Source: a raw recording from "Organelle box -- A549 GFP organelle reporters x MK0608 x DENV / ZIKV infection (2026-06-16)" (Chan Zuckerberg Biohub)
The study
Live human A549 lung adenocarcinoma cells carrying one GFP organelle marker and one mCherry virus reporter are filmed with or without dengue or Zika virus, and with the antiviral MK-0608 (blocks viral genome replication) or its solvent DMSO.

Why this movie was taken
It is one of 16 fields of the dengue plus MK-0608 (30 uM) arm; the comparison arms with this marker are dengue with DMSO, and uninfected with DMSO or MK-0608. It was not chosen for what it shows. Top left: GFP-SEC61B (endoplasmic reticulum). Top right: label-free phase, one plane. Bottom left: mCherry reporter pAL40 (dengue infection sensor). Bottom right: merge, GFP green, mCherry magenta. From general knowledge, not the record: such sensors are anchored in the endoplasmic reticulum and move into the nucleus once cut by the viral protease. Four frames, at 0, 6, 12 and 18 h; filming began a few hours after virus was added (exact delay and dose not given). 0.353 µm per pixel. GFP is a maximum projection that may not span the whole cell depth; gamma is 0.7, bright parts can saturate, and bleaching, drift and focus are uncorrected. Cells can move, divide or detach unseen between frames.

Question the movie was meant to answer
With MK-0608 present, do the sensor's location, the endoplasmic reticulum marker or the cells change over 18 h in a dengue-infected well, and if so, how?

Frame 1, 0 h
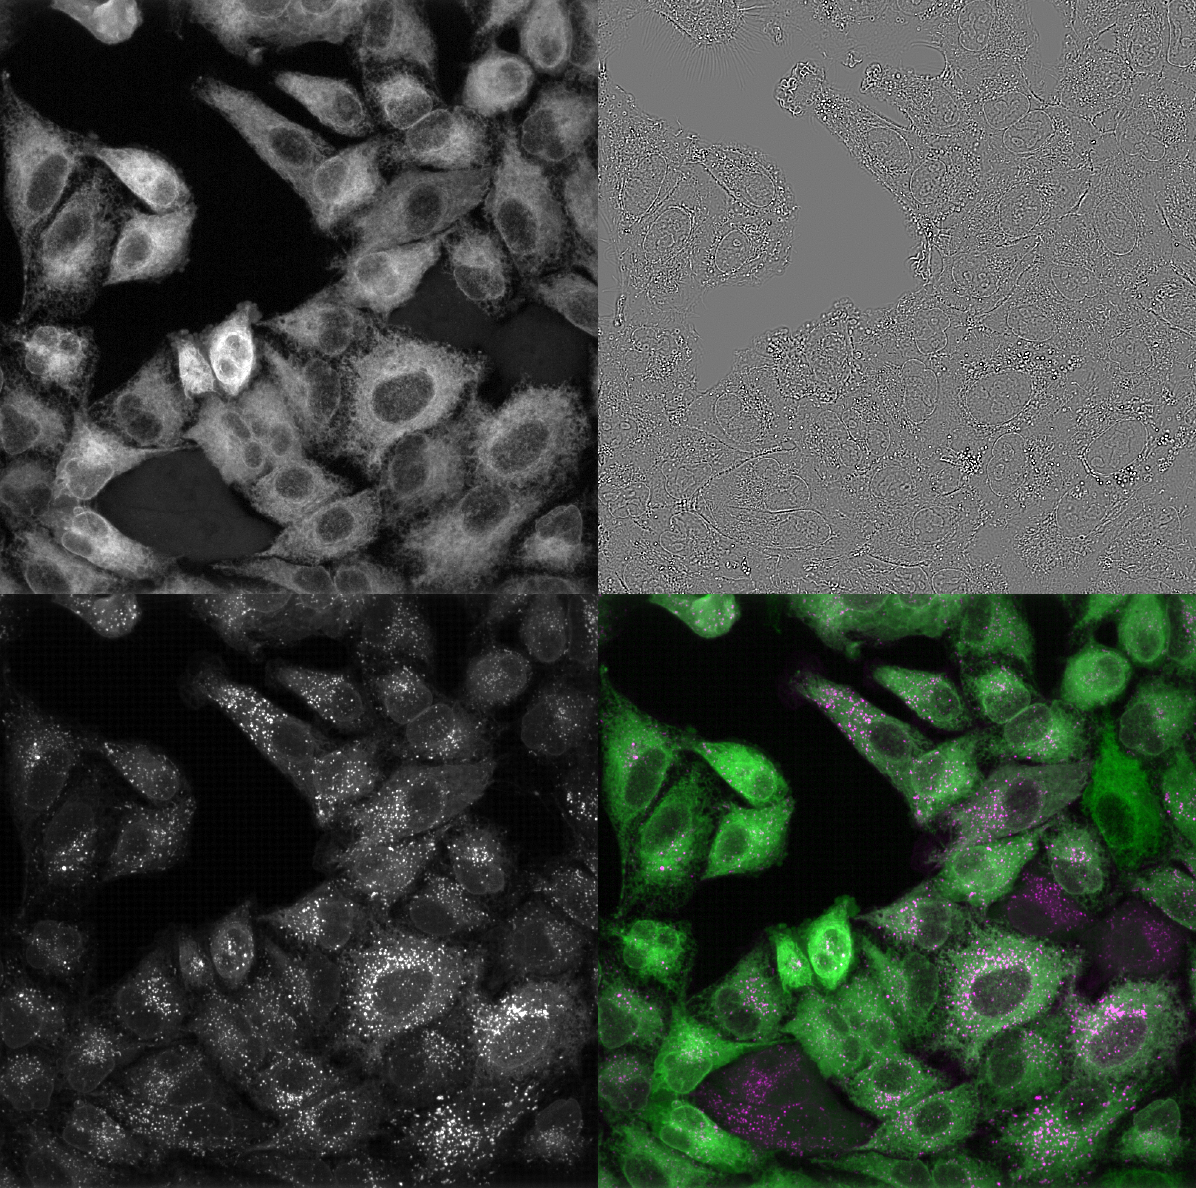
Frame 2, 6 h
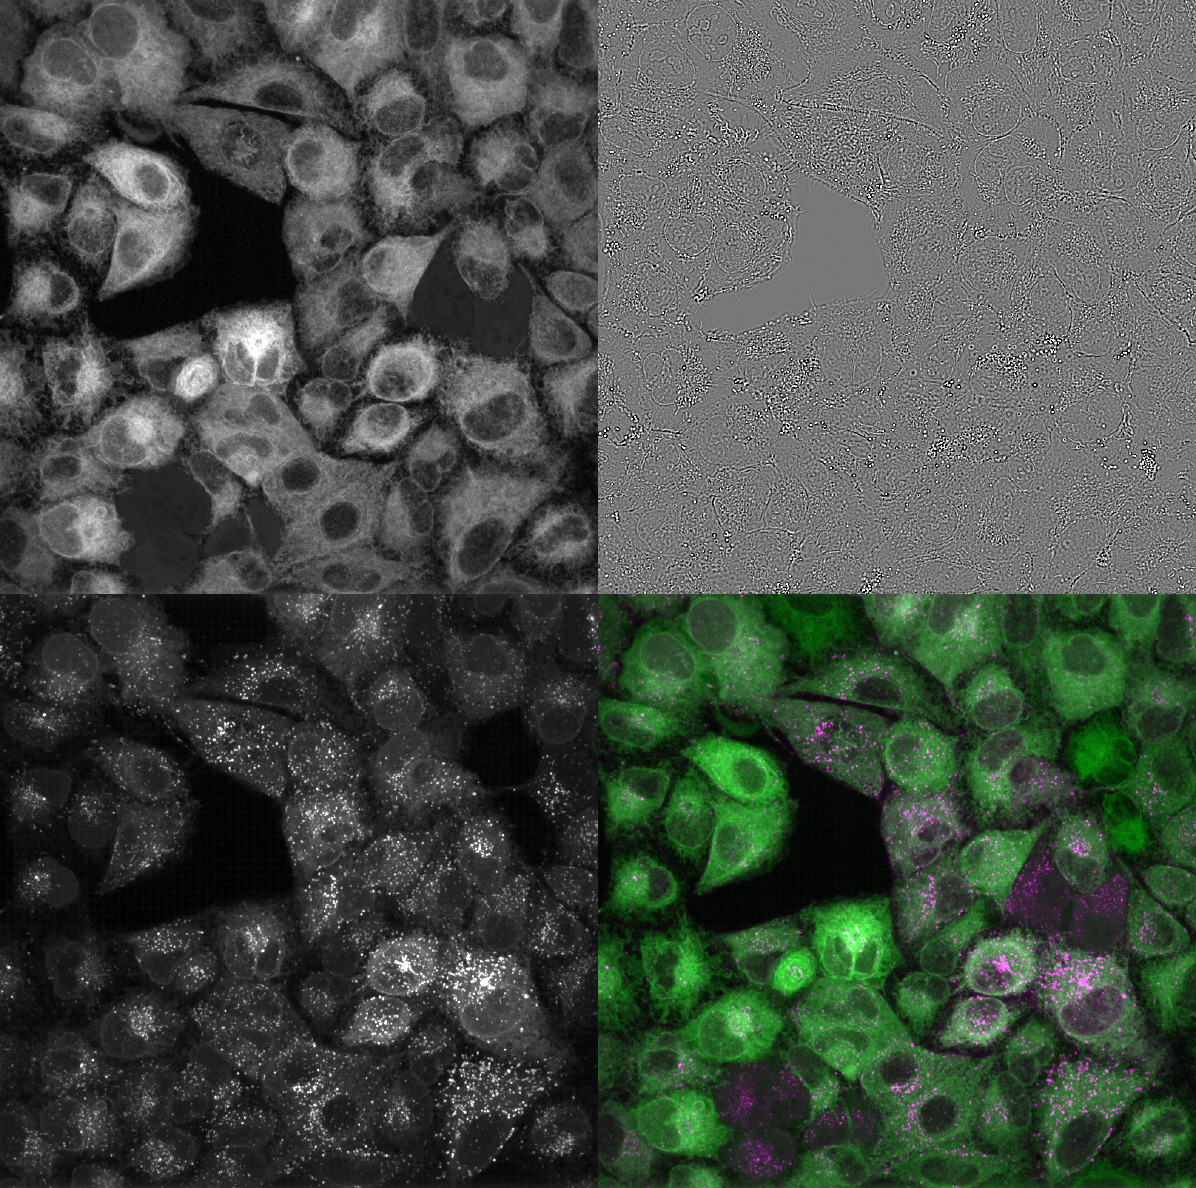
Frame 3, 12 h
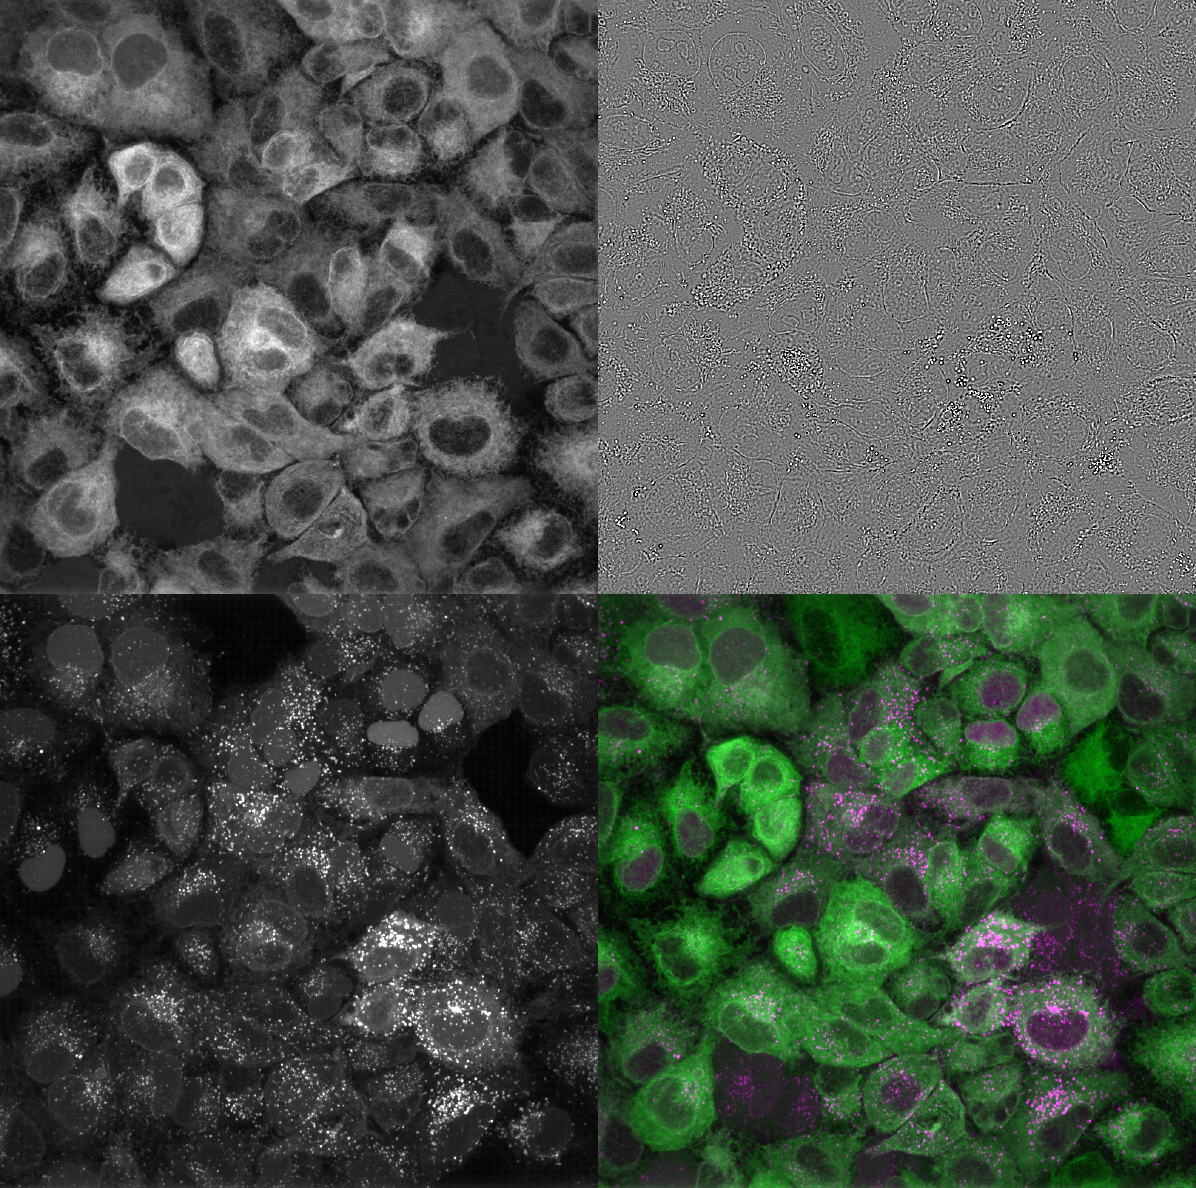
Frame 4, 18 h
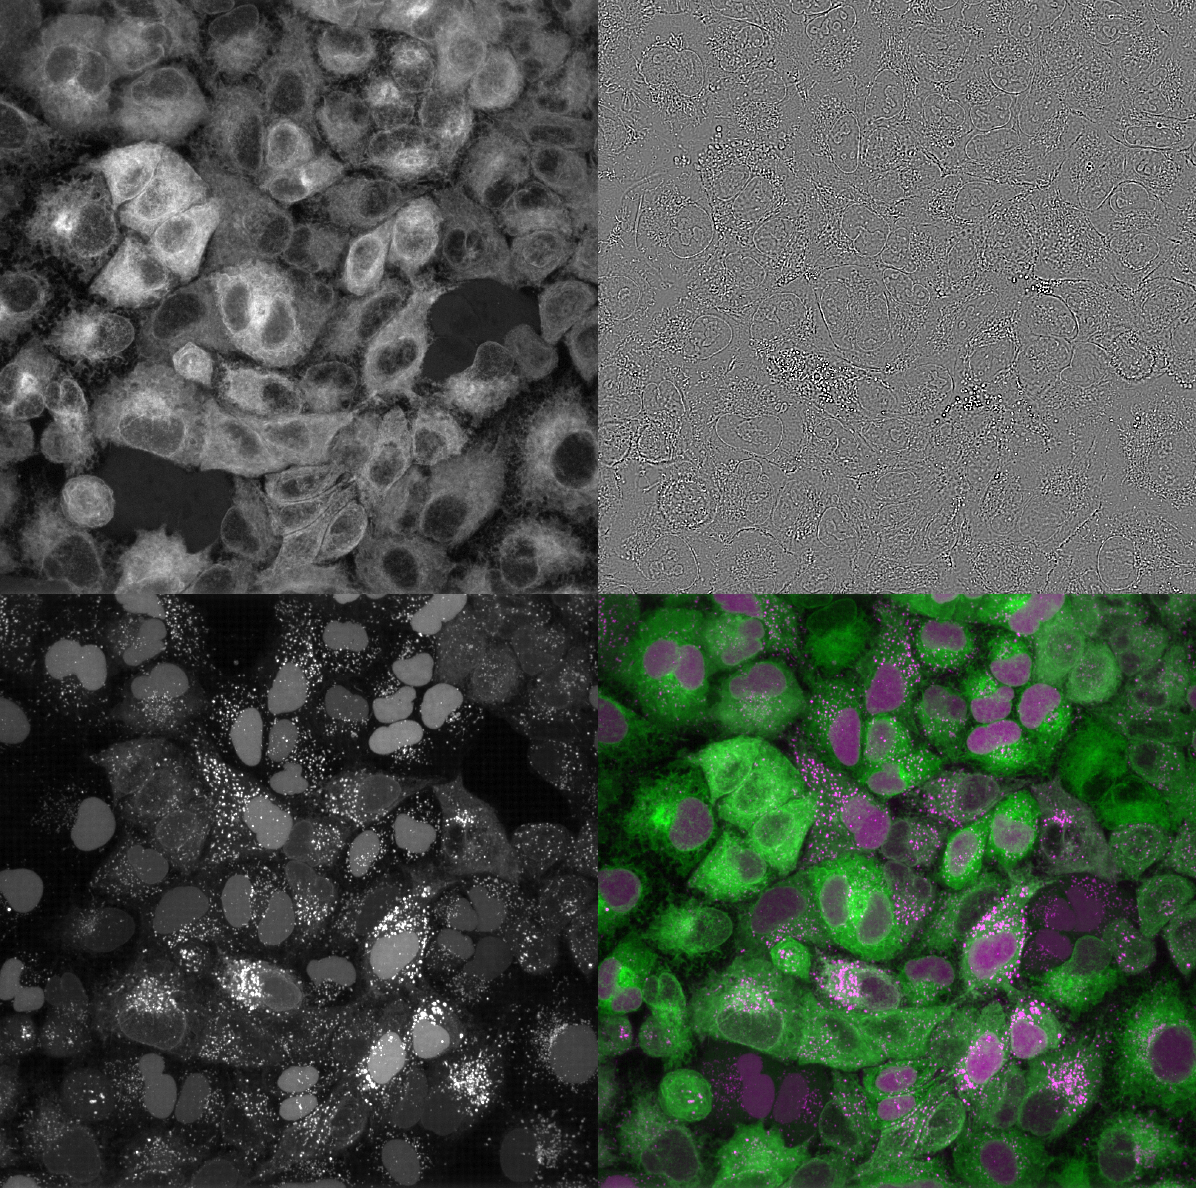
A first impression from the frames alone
Delayed, steep sensor release despite 30 uM MK-0608. Seen: no nucleus is convincingly filled at 0 or 6 h, a minority are at 12 h, and roughly half or more at 18 h, with weaker cytoplasmic haze in the positive cells. Established: the nucleoside analogue blocks genome copying, but incoming RNA can still be translated. Inference: either replication escapes in part, or a little protease slowly builds up cut sensor until it crosses a visible threshold. The steep late rise after a silent period fits residual replication or new rounds of infection slightly better than constant translation of input RNA, but four time points cannot separate them.

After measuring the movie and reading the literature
Antiviral delays dengue sensor signal, not blocks it
In the one well treated with a drug meant to stop dengue from copying itself, the infection signal appeared about six hours later than without the drug, yet about 79 of 129 cell nuclei scored in two fields were positive by 18 hours.

Dengue protease cuts an ER-anchored mCherry sensor and the freed part enters the nucleus (general principle; shown for a related reporter in PMC9640912). In the MK-0608 field the signal stays in the ER, nuclear rim and puncta at 0 and 6 h, enters a minority of nuclei at 12 h and many at 18 h. A strict detector gives 1, 0, 7 and 30 filled nuclei, and 2, 0, 9 and 26 in a second field of the same well. Hand-placed, unblinded points in both fields give 23 of 90 at 12 h and 79 of 129 at 18 h. The observation stands.

The controls limit the interpretation. Uninfected cells, with or without drug, show 0 or 1 strict detections per frame. The looser hand measure gives 8 of 67 there, so hand counts near 10-20% mean little. Vehicle-treated dengue cells start filling by 6 h and 37 of 42 are positive at 12 h in the field scored. The drug arm at 12 h looks like vehicle at 6 h, and at 18 h it lags vehicle at 12 h. Neither refutation set by the first reader occurs. The lag is therefore about 6 h early on and longer later. 'Steep' is not supported, because vehicle rises faster, and one pair in the second field is already faintly filled at 6 h.

Could processing produce this? GFP is stated to be a maximum projection; how the mCherry was projected is not stated. Projection can lay haze and puncta over nuclei, and probably causes some false positives. It cannot explain smooth filling, with loss of haze, only in infected wells shown under the same contrast.

The cause is untested. I favour incomplete inhibition: slower copying, so cells cross the sensor's threshold late. A quoted EC50 of 5-15 uM makes residual copying at 30 uM unsurprising. Of six nuclei followed provisionally, three went from ratio about 1.3-1.5 to 3.5-10 within 6 h and a fourth rose later, which resembles amplification; two stayed near 1 to 12 h, which slow accumulation would also give. Translation of incoming genomes alone is not excluded. A mixture test could not establish all-or-none behaviour, since an uninfected field also preferred two populations. One well per arm means dose or timing differences between wells remain possible.

The record has no paper and states no result. Related reporters switch from about 8-12 h after infection, and the compound is a known polymerase inhibitor that delays flavivirus disease. I found no report combining the two. It is an expected partial effect of a known inhibitor, clearly visible but of modest novelty.

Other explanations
1. Translation of incoming RNA only, with slow build-up of protease or cut sensor (about 18%). For: a polymerase inhibitor need not block translation of incoming genomes; the sensor integrates cleavage; graded intermediates exist. Against (inference): some followed nuclei go from ratio about 1.5 to 5-10 in 6 h, which suits amplification better than constant input; variable uptake with a threshold could mimic this. Not excluded.
2. Second-round spread (about 5%). For: late rise. Against: positives already at 12 h, while published onset after infection is itself about 8 h and half-maximum about 14 h (PMC9640912). Some contribution to the 18 h frame is possible.
3. Well-to-well difference in virus dose, density or timing, or lower susceptibility of drug-treated cells (about 12%). For: one well per arm; main field is dense. Against: two D1 fields of different density behave alike; nothing else tests it.
4. Spontaneous or drug-induced nuclear entry: not supported, strict detections 0-1 per frame in uninfected fields; the looser hand measure gives 8/67 false positives without visibly filled nuclei.
5. Bleaching, focus, saturation, projection or mitotic mixing: none explains filling confined to infected wells under the same contrast and processing. Mitotic or rounded cells can give diffuse signal and a few false detections.

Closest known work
Nearest opened: PMC9640912: FlavER, an ER-anchored reporter released to the nucleus by the dengue protease; onset about 8 h, half-maximum about 14 h after infection, none in mock. Same sensor principle; differs in U2OS cells, and no polymerase inhibitor in the passages read.
PMC12336820 (opened): same reporter family; onset about 8 or 12 h depending on cleavage motif, so apparent onset depends on sensor sensitivity. No replication inhibitor in the passages read.
PMC4862633 (opened): 7-deaza-2'-C-methyladenosine (MK-0608, 7DMA) on Zika; polymerase inhibitor, quoted flavivirus EC50 5-15 uM, weaker block at lower dose, delayed disease in mice. Bulk Zika assays rather than single-cell dengue protease sensing.
PMC7229856 (not opened; abstract): genome serves for both translation and replication. PMC11271582 (not opened; abstract): another dengue inhibitor.
Left as new: only the pairing of this compound with a dengue protease sensor in live A549 cells, and the size of the lag in one well.

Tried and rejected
Percentile-threshold segmentation with GFP holes and component search with a loose 1.5 ratio outlined puncta clouds and gaps and gave similar 'positive' fractions in uninfected cells, so both were rejected. The strict detector separated DMSO 12-18 h from uninfected fields. Hand points were added for denominators, but gave 8/67 positives in uninfected fields. Mixture test for bimodality: not diagnostic. Provisional follow-up of six nuclei: four rose, two stayed near 1.0-1.2 to 12 h. No systematic tracking or clustering test, because of division and 6 h gaps. Searches for a direct precedent found none.

